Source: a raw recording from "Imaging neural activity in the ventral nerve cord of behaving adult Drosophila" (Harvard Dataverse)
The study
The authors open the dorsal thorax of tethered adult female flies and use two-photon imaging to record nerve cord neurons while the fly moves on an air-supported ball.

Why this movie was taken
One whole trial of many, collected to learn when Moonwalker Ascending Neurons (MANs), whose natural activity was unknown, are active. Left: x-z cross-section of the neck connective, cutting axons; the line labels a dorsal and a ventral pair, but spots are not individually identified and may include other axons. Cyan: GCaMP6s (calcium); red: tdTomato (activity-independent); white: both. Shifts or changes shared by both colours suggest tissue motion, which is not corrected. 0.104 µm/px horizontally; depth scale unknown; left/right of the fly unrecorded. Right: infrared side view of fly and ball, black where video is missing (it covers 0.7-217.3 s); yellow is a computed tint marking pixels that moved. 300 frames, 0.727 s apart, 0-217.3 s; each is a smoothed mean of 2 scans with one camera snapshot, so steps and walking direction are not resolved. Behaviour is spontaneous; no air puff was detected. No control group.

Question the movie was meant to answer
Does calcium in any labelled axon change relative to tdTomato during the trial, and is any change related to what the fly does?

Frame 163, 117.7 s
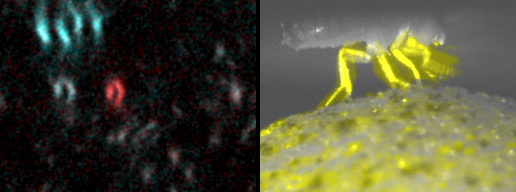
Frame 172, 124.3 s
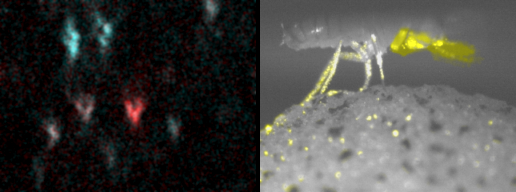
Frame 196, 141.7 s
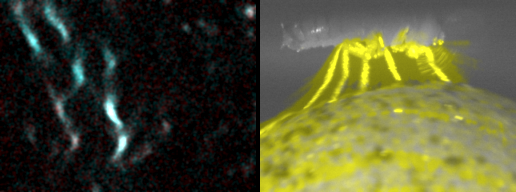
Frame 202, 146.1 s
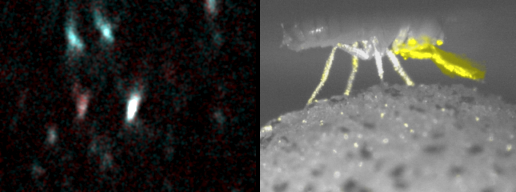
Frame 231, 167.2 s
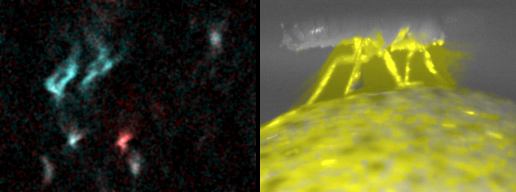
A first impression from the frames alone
One usually quiet lower axon shows a single abrupt, intense calcium event that no other bout reproduces. Seen: the axon is tdTomato-dominated until 140.3 s. Its two successive images then differ within one sample at 141.0 s. It stays intensely GCaMP6s-rich through 146.1 s, near the top of the display range, and fades to tdTomato dominance by about 149.7 s after the ball stops. Its partner reaches only balance, and the upper pair, already high, does not change to match. Other walking-like bouts give no comparable rise. Inference: it may report something rare and one-sided, such as a sharp turn, a slip or a postural correction, or it may be a different neuron from the bout-following axons. A sub-second rise held for five seconds also suggests sustained firing rather than one brief burst. There is one strong event, so any behavioural meaning is a guess.

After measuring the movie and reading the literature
Lower paired neck axons often fire unequally
In one walking fly, one of two matching lower axons in the neck switched on abruptly for about five seconds, more strongly than its partner, and in the two flies where both could be measured 9 of 15 strong calcium events in such axons left the partner near its usual level; what the fly was signalling is untested.

What cannot be tested comes first: no single-cell label, no measured ball rotation and no leg-load measure exist in these files, so neuron identity and behavioural meaning remain open.

The flies carry calcium-sensitive GCaMP6s and activity-independent tdTomato in moonwalker ascending neurons, seen as upper and lower pairs of spots in the neck. The first reader saw the right-hand lower axon light up once, at 141 s.

The event is real. The axon's cyan/red ratio sits near 0.35; the two scans averaged in frame 195 give 0.53 and 1.35, where repeat scans normally agree to about 0.05. It peaks near 1.56, is still 1.29 at 145.4 s, and decays once the fly stops. In still frames tdTomato brightness, width and position are steady while green changes, so a new axon entering the plane is unlikely. There is no depth projection. Averaging two scans and smoothing blur timing, and clipping hides the true peak, but neither creates the rise, which unsaturated pixels and single-scan copies also show.

Several results go against the first description. The event is the largest of 4 in this axon, not the only one. The partner rises about 1.5 s earlier, to 2.2 robust SD against 9.9, so the event is unequal rather than strictly one-sided. In this fly the lower pair is coupled above chance (r=0.36, null to 0.29), and the axon weakly follows the upper pair (0.25, null to 0.19).

Still, the lower pair is far less synchronous than the upper one (0.36 against 0.98), and measurement noise does not explain this (reliability about 0.95). Fly 5, the only other movie with both lower axons visible, is clearer: lower r=-0.04, upper 0.98. Across both flies, 9 of 15 lower-axon events leave the partner within 1 SD of its median (3 of 6 in fly 4, 6 of 9 in fly 5). The 141 s event is not one of the 9. Flies 1 and 2 cannot test this.

Meaning: turning remains possible, since only 2 of 15 events peak with the ball still. One of these, the largest in fly 5, climbs to its peak in standing, which argues against turning as the sole cause. A crude motion index showed nothing and was not validated.

The nearest paper is the source, PMC6197219: it names both pairs and analyses the dorsal one. It ties one-sided activity in another neuron, DNa01, to turning. PMC10076225 reports asynchronous ascending pairs as a known kind; its figures and tables were not seen. What is left as new is modest: the lower, probably ventral, pair is active and often unequal between sides, in two flies, one trial each.

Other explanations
1. Another axon or tissue shift entering the plane: red brightness, width, centroid and spacing are steady, and the signal persists in still frames 202-206. About 3%.
2. Display, projection or averaging: cyan clipping hides the true peak but does not create the rise, which unsaturated pixels and single-scan copies in one frame also show. There is no depth projection; each frame averages 2 scans and is smoothed. About 1%.
3. Common bout-linked drive with unequal gain: fits C-D and A-D coupling in fly 4 and the partner's earlier rise. Fits poorly the fly 5 cases where one side rises as the other falls. About 25% as the whole account of fly 4's event.
4. Turn signal, as in DNa01 or turn ANs: only 2 of 15 events peak with the ball still (both in fly 5), so most are compatible with turning. Against it as the sole cause, fly 5's largest D event climbs to its peak and stays near 2 while the ball is still (147-150 s). A crude motion index gave r=0.11 (null -0.15 to 0.15) but was not validated. About 35% as a contributor.
5. Slip, posture or uneven leg load: fits persistence into standing in that one event and the near-pause at 141 s. About 25%; not testable here.
6. Foreleg grooming: D is already decaying in frames 202-206, and grooming near 56 and 112 s has low D. About 5%.
7. Air puff: none in fly 4; in fly 5 the nearest earlier puff to the largest event is about 5 s before. About 3%.

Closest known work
- PMC6197219 (opened, passages): nearest; same data and line. Same: upper-pair correlation (0.96 there; 0.96-0.98 here). It also reports weakly correlated left and right DNa01 (r=0.53) with one-sided events marking turning. Differs: DNa01 is a different, descending neuron, and the ventral MAN pair was not analysed.
- PMC10076225 (opened, passages): includes the MAN driver; some AN pairs (turn ANs SS51046, sometimes eye-groom ANs) are asynchronous and walk ANs synchronous. MANs are described by pushing and backward walking, with no dorsal/ventral split in the passages read. Its ROI figures and tables were not seen, so a ventral MAN trace there cannot be excluded.
- PMC7710706, PMC12222017, PMC11185702: not opened; titles and openings only.

LEFT AS NEW: that the lower, probably ventral, pair of this line is active and often unequal between sides, in two flies.

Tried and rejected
- Whole-image registration on red: poor because of scan distortion. Replaced by matching the two lower axons at their fixed offset.
- Peak-pixel ratios: saturated. Replaced by unsaturated-pixel ratios.
- Ball upper/lower motion index for turning: no relation, not validated.
- Onset detector: found only the 141 s onset for D in fly 4, with a C onset within 3 frames (1 of 1), and 2 of 10 in fly 5. It missed smaller visible rises, so the threshold count of a check is used; both agree that the 141 s event has a C rise beside it.
- 'Independent' lower axons (my earlier wording): withdrawn, since fly 4's C-D correlation is above the shift null.
- 'Outlasts or begins without movement' as a general property: withdrawn; 2 of 15 events peak with the ball still.
- A check failed on a syntax error.

